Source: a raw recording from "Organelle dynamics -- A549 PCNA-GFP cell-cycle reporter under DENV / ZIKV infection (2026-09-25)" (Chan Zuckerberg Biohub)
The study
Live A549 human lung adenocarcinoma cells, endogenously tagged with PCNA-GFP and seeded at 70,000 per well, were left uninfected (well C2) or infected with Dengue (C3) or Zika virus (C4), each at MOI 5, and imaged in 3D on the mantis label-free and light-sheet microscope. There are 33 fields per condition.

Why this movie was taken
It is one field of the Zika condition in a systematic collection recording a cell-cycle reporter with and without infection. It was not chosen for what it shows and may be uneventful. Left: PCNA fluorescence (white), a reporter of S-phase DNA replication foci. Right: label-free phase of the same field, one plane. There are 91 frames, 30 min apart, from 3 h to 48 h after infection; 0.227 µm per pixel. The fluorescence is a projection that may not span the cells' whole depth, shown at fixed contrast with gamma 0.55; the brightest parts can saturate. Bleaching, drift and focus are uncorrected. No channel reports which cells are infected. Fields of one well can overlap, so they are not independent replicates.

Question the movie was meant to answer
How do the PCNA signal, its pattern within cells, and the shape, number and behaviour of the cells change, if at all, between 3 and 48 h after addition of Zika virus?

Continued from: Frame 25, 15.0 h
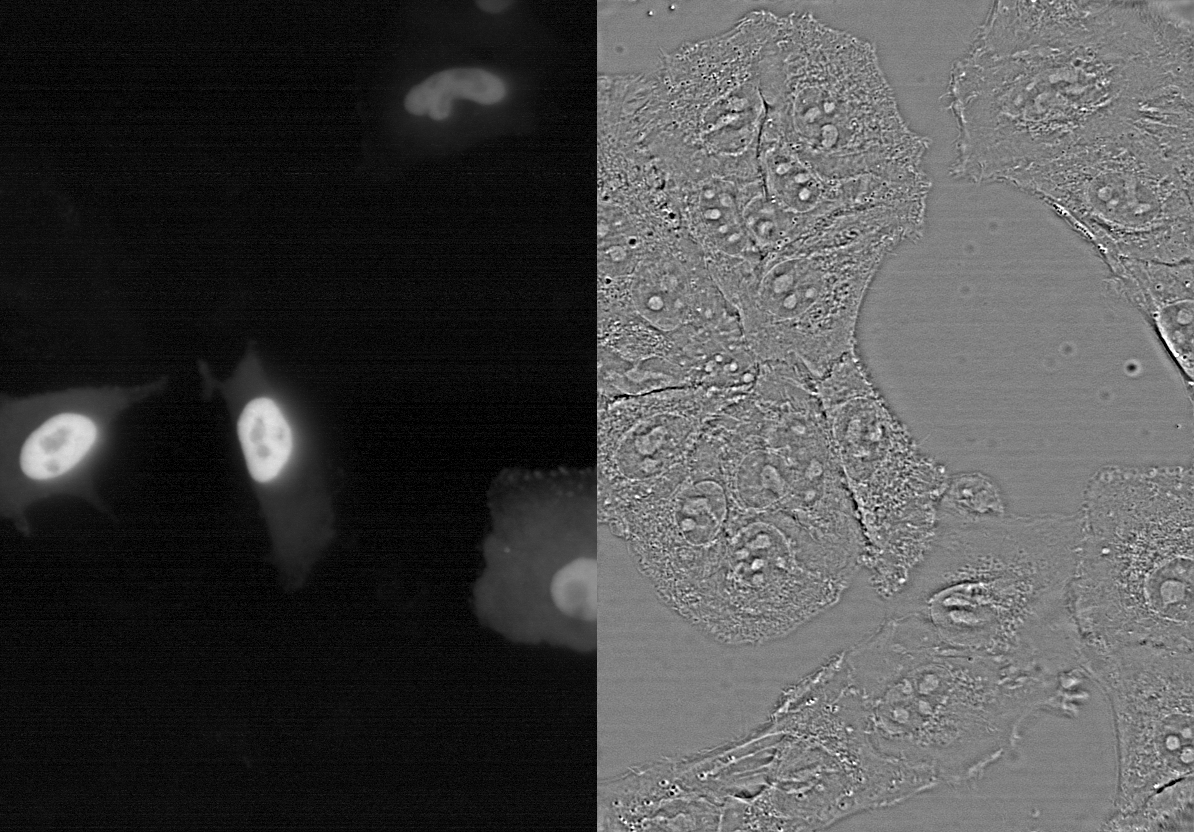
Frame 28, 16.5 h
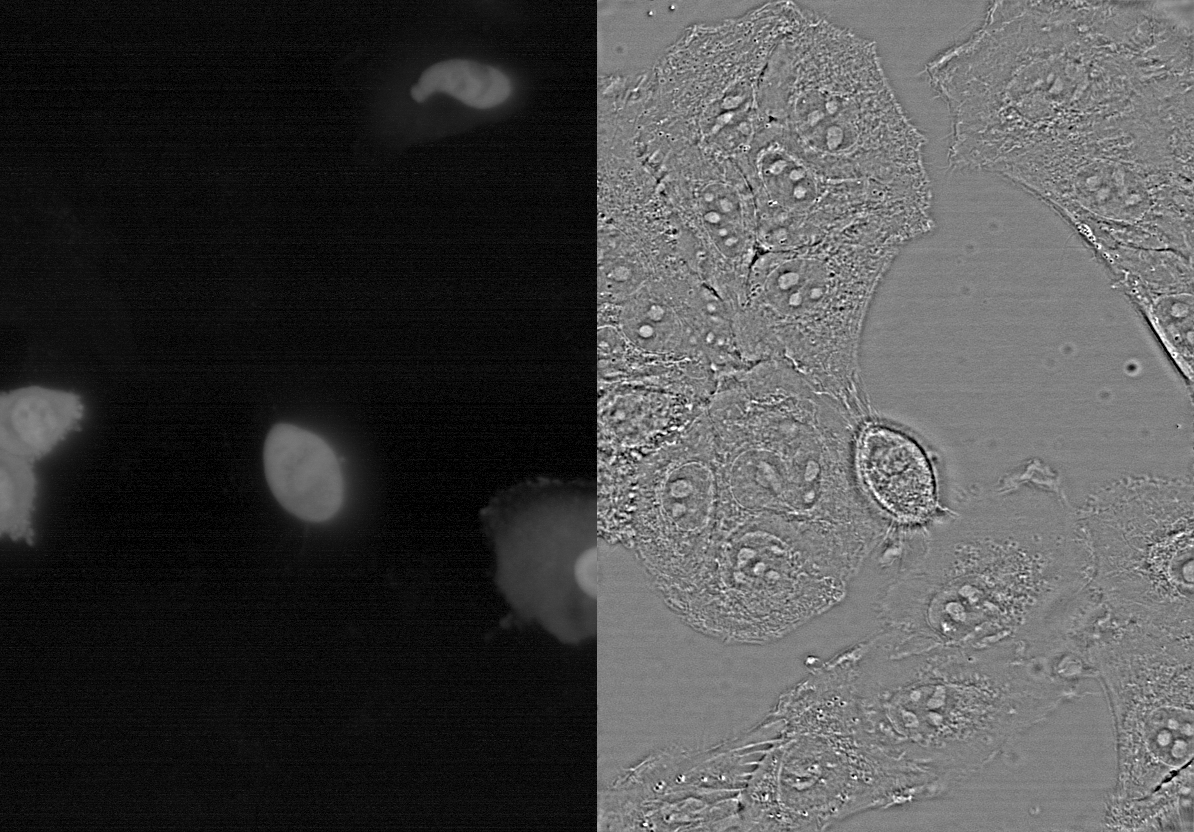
Both PCNA-GFP sisters move from G2 into mitosis, about an hour apart. The one against the island enters first: between 15.0 and 15.5 h it rounds up and its bright nucleus gives way to PCNA spread evenly through the cell, because the nuclear envelope has broken down and the nuclear pool mixes into the cytoplasm. The lower brightness therefore reflects dilution, not PCNA loss. It has divided by 16.0 h into two round daughters, each with a faint darker band, probably condensed chromosomes excluding PCNA. By 16.5 h they are flattening with ruffled edges, and weak nuclear signal with nucleolar gaps suggests import has restarted.

The sister facing open substrate keeps an intact, increasingly notched nucleus until 16.0 h. By 16.5 h it is rounded on retraction fibres, with diffuse PCNA and no visible nucleus, but has not yet divided.

G2 lasted roughly 1-2 h in each, so neither shows a G2 block, whatever its infection status. The bent G1 nucleus and the field-edge cell keep smooth PCNA. No vacuolation or death is evident.

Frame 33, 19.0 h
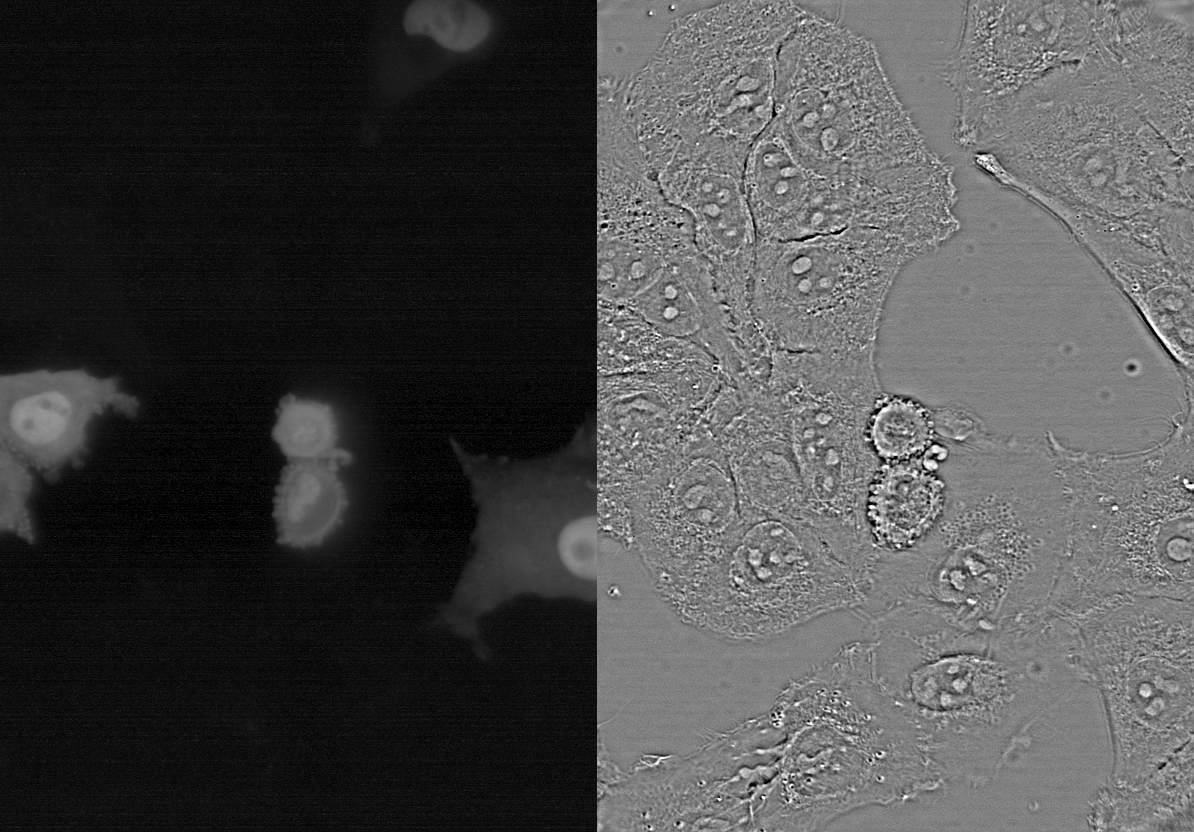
The second PCNA-GFP sister also completes mitosis, but its daughters leave the rounded state slowly. At 17.0 h PCNA is diffuse in a round cell with a faint darker band, probably condensed chromosomes excluding it. The cell is still round at 17.5 h and has divided by 18.0 h, so mitosis took roughly 1-2 h, somewhat longer than its sister's.

By 19.0 h brighter PCNA regions inside both daughters suggest nuclear import is restarting, irregularly in the larger, lower one. Both remain round and covered in small blebs, with beaded material at their junction. Blebbing is common around cytokinesis, but the earlier sister's daughters were flattening within half an hour. Delayed re-adhesion, stress or early injury are all possible; death is not shown.

Those earlier daughters are respreading, and the one in better view has strong nuclear PCNA around nucleoli, consistent with G1. The bent nucleus partly unfolds and stays smooth. The field-edge cell's rounded lamella becomes concave between pointed corners, indicating local retraction. No clear vacuolation appears.

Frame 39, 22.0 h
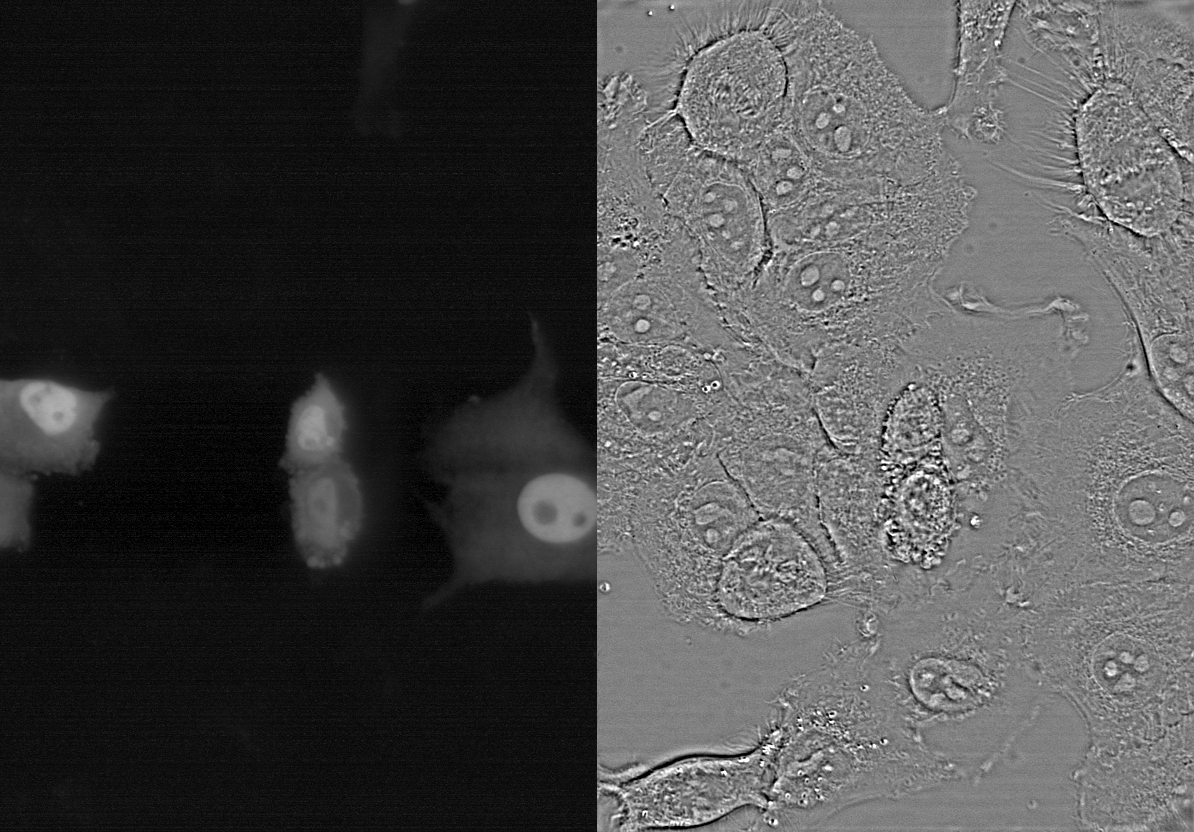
Several untagged cells contract or enter mitosis while the late-dividing PCNA-GFP daughters still fail to spread. An island cell beside these daughters draws in at 21.0 h, and two smaller bodies occupy its place at 21.5 h before flattening, so it probably divided. By 22.0 h two more island cells and one across the gap have rounded up with obscured nuclei, two of them on retraction fibres. Mitotic rounding is likely, but without daughters, transient contraction remains possible, as for the cell that narrows at the lower island.

Four hours after dividing, the late daughters stay compact and blebbed. The upper one imports PCNA around nucleolar gaps and extends a short process, so it is alive and rebuilding its nucleus. The lower one has weaker, uneven nuclear PCNA beside a persistent PCNA-poor region, perhaps an inclusion or abnormal nuclear compartment. This prolonged delay makes stress or a faulty division more plausible, but does not implicate Zika. The earlier sister's daughter in best view and the field-edge cell keep smooth nuclear PCNA, outside S phase.

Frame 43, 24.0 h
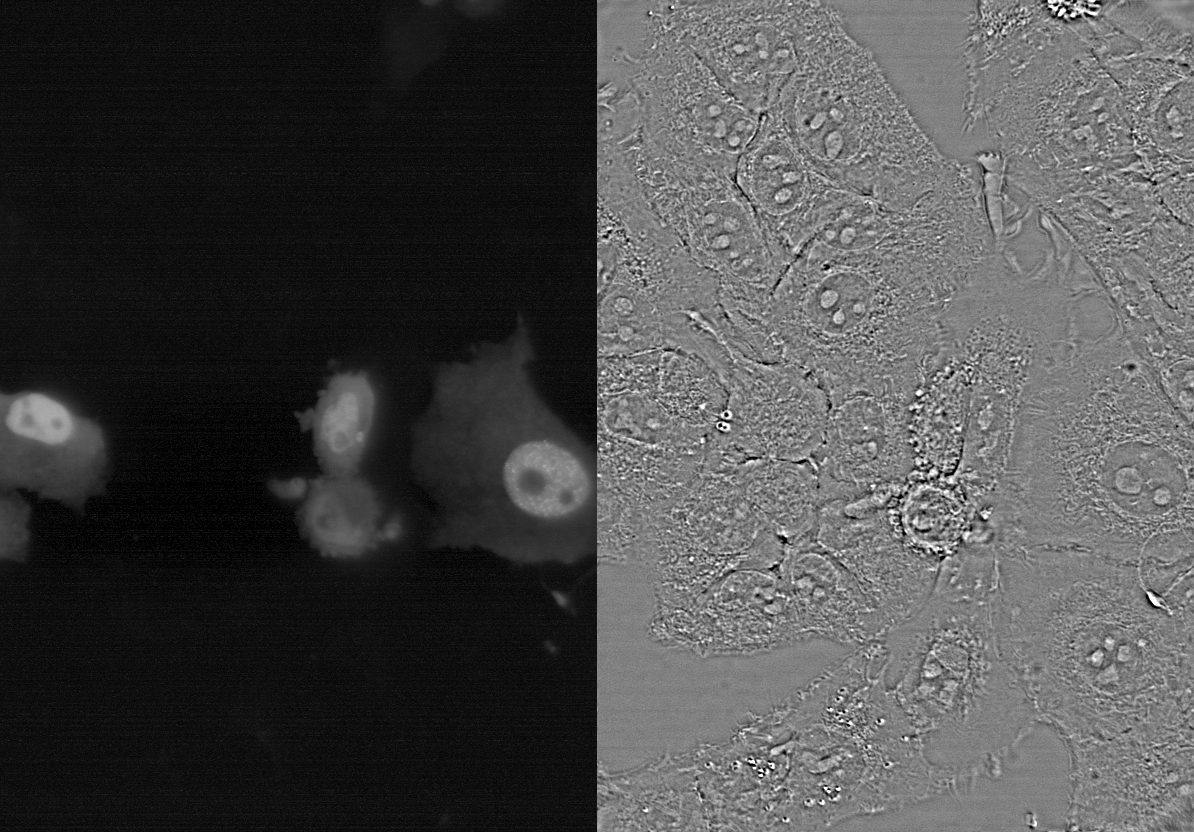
The dim PCNA-GFP field-edge cell enters S phase. Its nuclear PCNA is smooth through 23.5 h, then at 24.0 h many fine foci appear around the nucleoli, the usual early-S pattern as clamps load at newly fired origins. It had therefore probably been in G1, and a G1/S block does not hold in this cell, whatever its infection status. The earlier sister's daughter stays smooth.

The rounded untagged cells from 22.0 h flatten quickly. Paired smaller cells replace the lower-island one by 23.0 h, and extra nuclei in the upper island and across the gap show that those cells divided too. Another lower-island cell contracts at 23.0-23.5 h and two flattening cells with a new border between them occupy its place at 24.0 h, so mitoses continue in close succession. The narrowed cell at the lower island simply respreads, so that was contraction.

Six hours after division, the late daughters still bleb. The upper elongates slightly and keeps nuclear PCNA around a ring-like structure. The lower rounds up, with weak nuclear contrast and protrusions that come and go, suggesting worsening stress. It retains cytoplasmic PCNA, so lysis is unlikely. A rounded, blebbed, PCNA-positive cell also appears at the top edge; mitosis and injury both remain possible.

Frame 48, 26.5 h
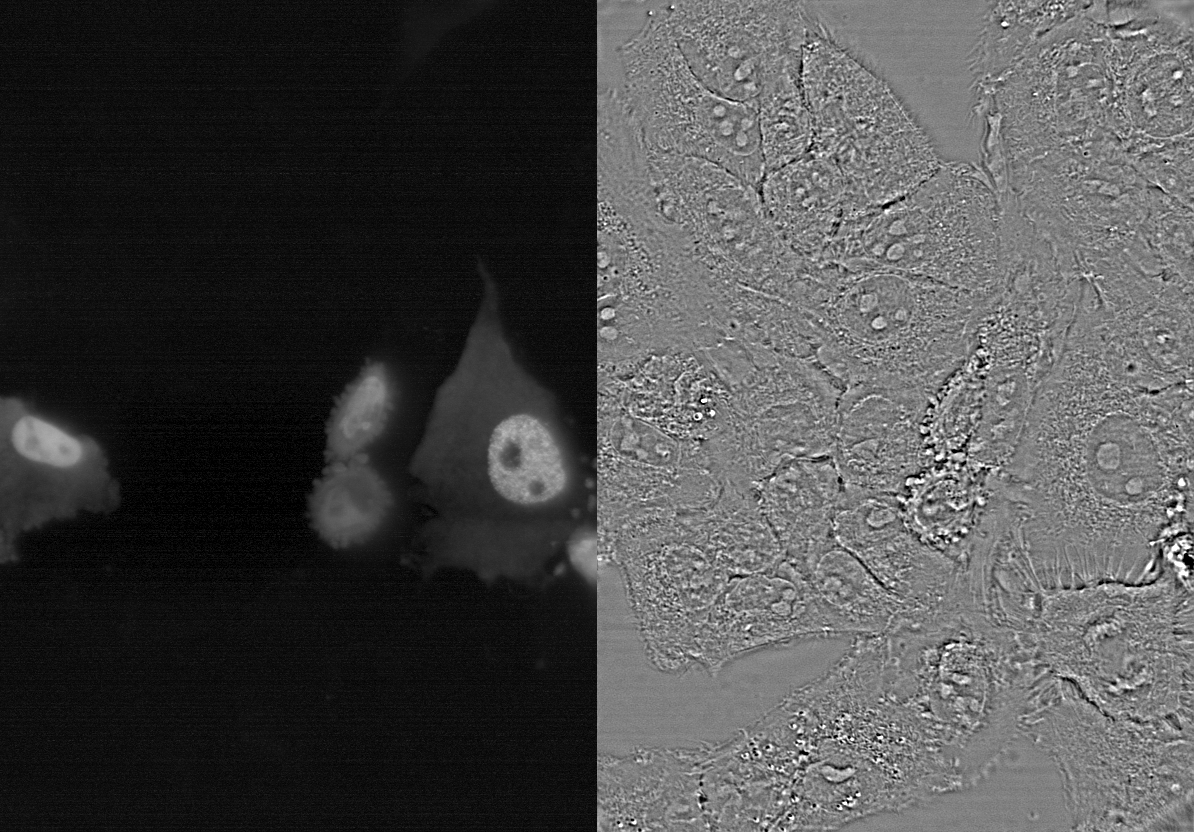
The field-edge cell commits to DNA replication. Its fine PCNA foci strengthen by 24.5-25.0 h and still fill the nucleus as a dense, mottled texture at 26.5 h, consistent with many active forks in early S. Meanwhile it pulls its far end into a narrow tail and spreads a ruffled margin opposite, so replication and motility continue together. The earlier sister's daughter keeps smooth PCNA, probably still in G1.

A lower-island untagged cell probably divides: it contracts at 24.5 h, becomes two compact bodies at 25.0 h and respreads by 25.5 h. An upper-island cell rounds at 25.5 h and flattens by 26.0 h; an apparent extra nucleus suggests division.

The late daughters still bleb 8.5 h after dividing, and nuclear PCNA contrast remains weak in the lower one, so stress persists without lysis. Another bright, rounded PCNA-positive cell enters beside the field-edge cell, while an untagged neighbour retracts on fibres. Refractile perinuclear granules look more widespread in one lower cell; lipid droplets, lysosomes or early vacuoles could explain them.

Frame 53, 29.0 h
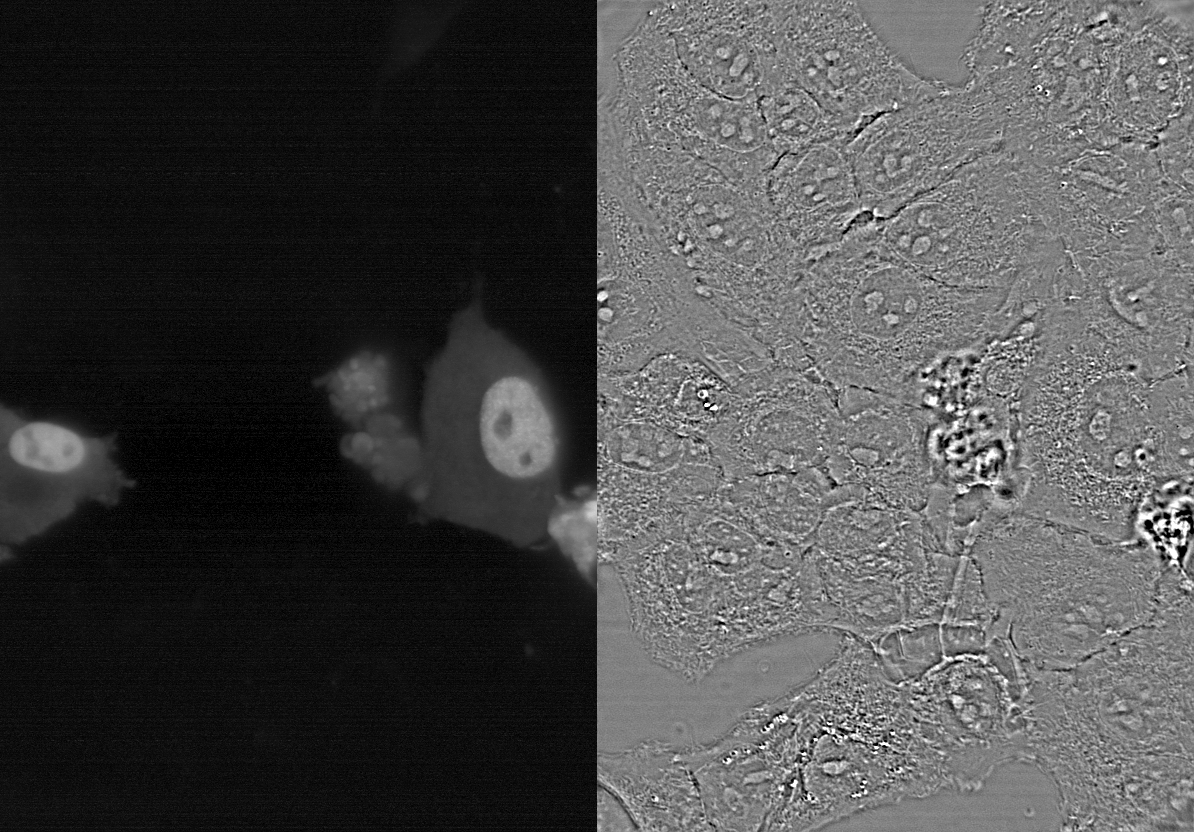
The late-dividing PCNA-GFP daughters are now probably dying, about 10 h after they separated. At 27.5 h they still have a recognizable cell body with short blebs. By 28.0 h both have collapsed almost together into clusters of large, rounded lobes, with no clear nuclear outline, and they stay shrunken and highly refractile through 29.0 h. This resembles apoptosis, in which caspase-driven actomyosin contraction produces lobes and the nucleus is dismantled. Retained PCNA in the lobes argues against immediate lysis. Their near-synchrony suggests inherited damage or shared death-regulator levels; Zika remains a possible cause, as does faulty mitosis. The blebbed cell beside the field-edge cell becomes similarly lobed, so it is probably dying too.

The field-edge cell loses most of its replication foci. PCNA is mottled until 27.5 h, then from 28.0 h is almost as even as it was in G1, only about 4 h after S phase began and without a mid- or late-S pattern. Replication has therefore probably slowed or stopped early rather than finished, although slight defocus could add to the smoothing. Its tail and broad margin shorten. The earlier sister's daughter remains smooth.

An upper-island cell contracts and divides at about 27.0 h, giving two flat, nucleated cells by 28.0 h, so untagged neighbours still cycle.

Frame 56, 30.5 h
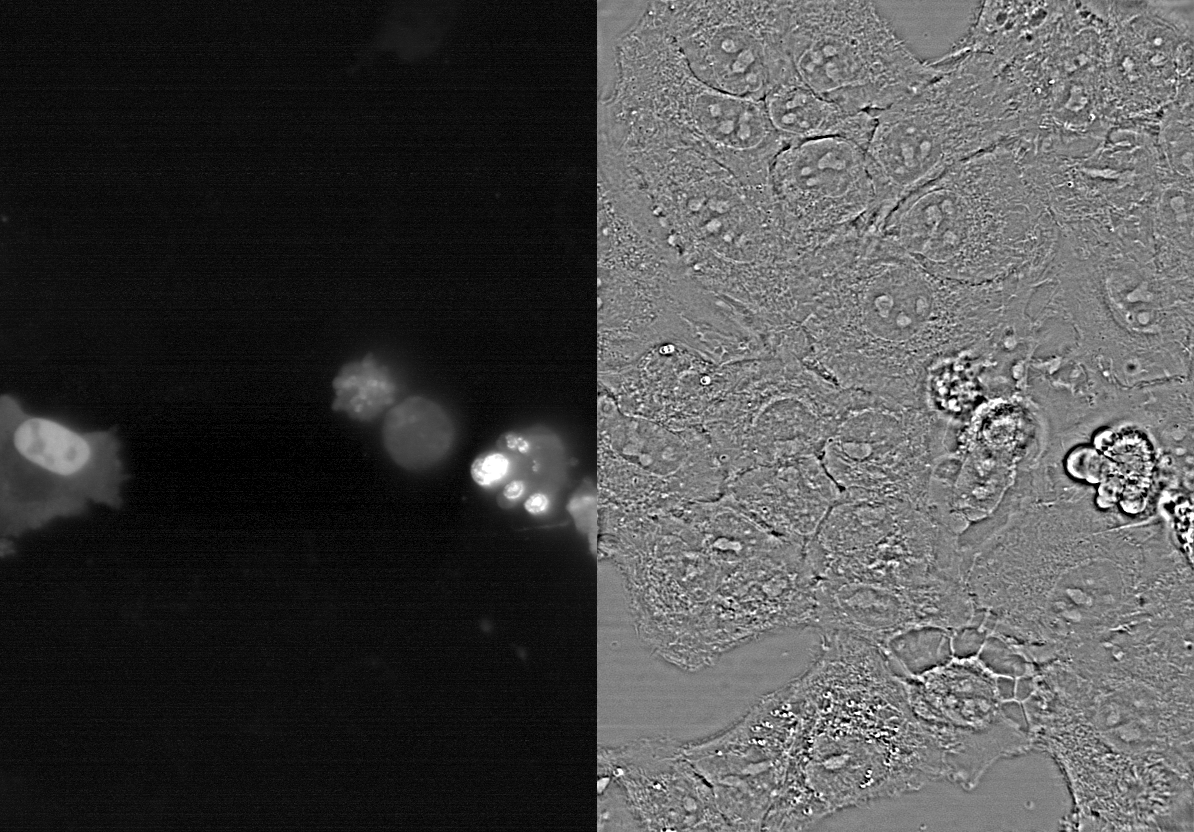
The field-edge cell now dies, very probably by apoptosis, about 6 h after entering S phase and about 2 h after its replication foci faded. It first loses adhesion gradually, pulling in its margins and thin tail by 30.0 h while its nucleus stays intact, with nearly smooth, faintly mottled PCNA. Within the next half hour it collapses into a lobed, refractile body, and its oval nucleus is replaced by several intense PCNA clumps. This fits caspase-driven contraction and nuclear fragmentation, with PCNA trapped in condensed fragments; compaction and saturation may exaggerate the brightness. Since replication was already failing or paused, the cell may have been committed to death some hours before it collapsed.

The lower late daughter changes from lobes to a smooth, rounded body with almost uniform PCNA by 29.5 h. Swelling after apoptosis is likely, though retained PCNA argues against full rupture. Its sister remains lobed.

Four neighbouring PCNA-positive cells have thus died or are dying. Zika could be responsible, but so could phototoxicity or local stress. The earlier sister's daughter keeps smooth PCNA, and most untagged cells stay spread. Clear spaces around one lower cell are probably gaps bridged by retraction fibres, not vacuoles.

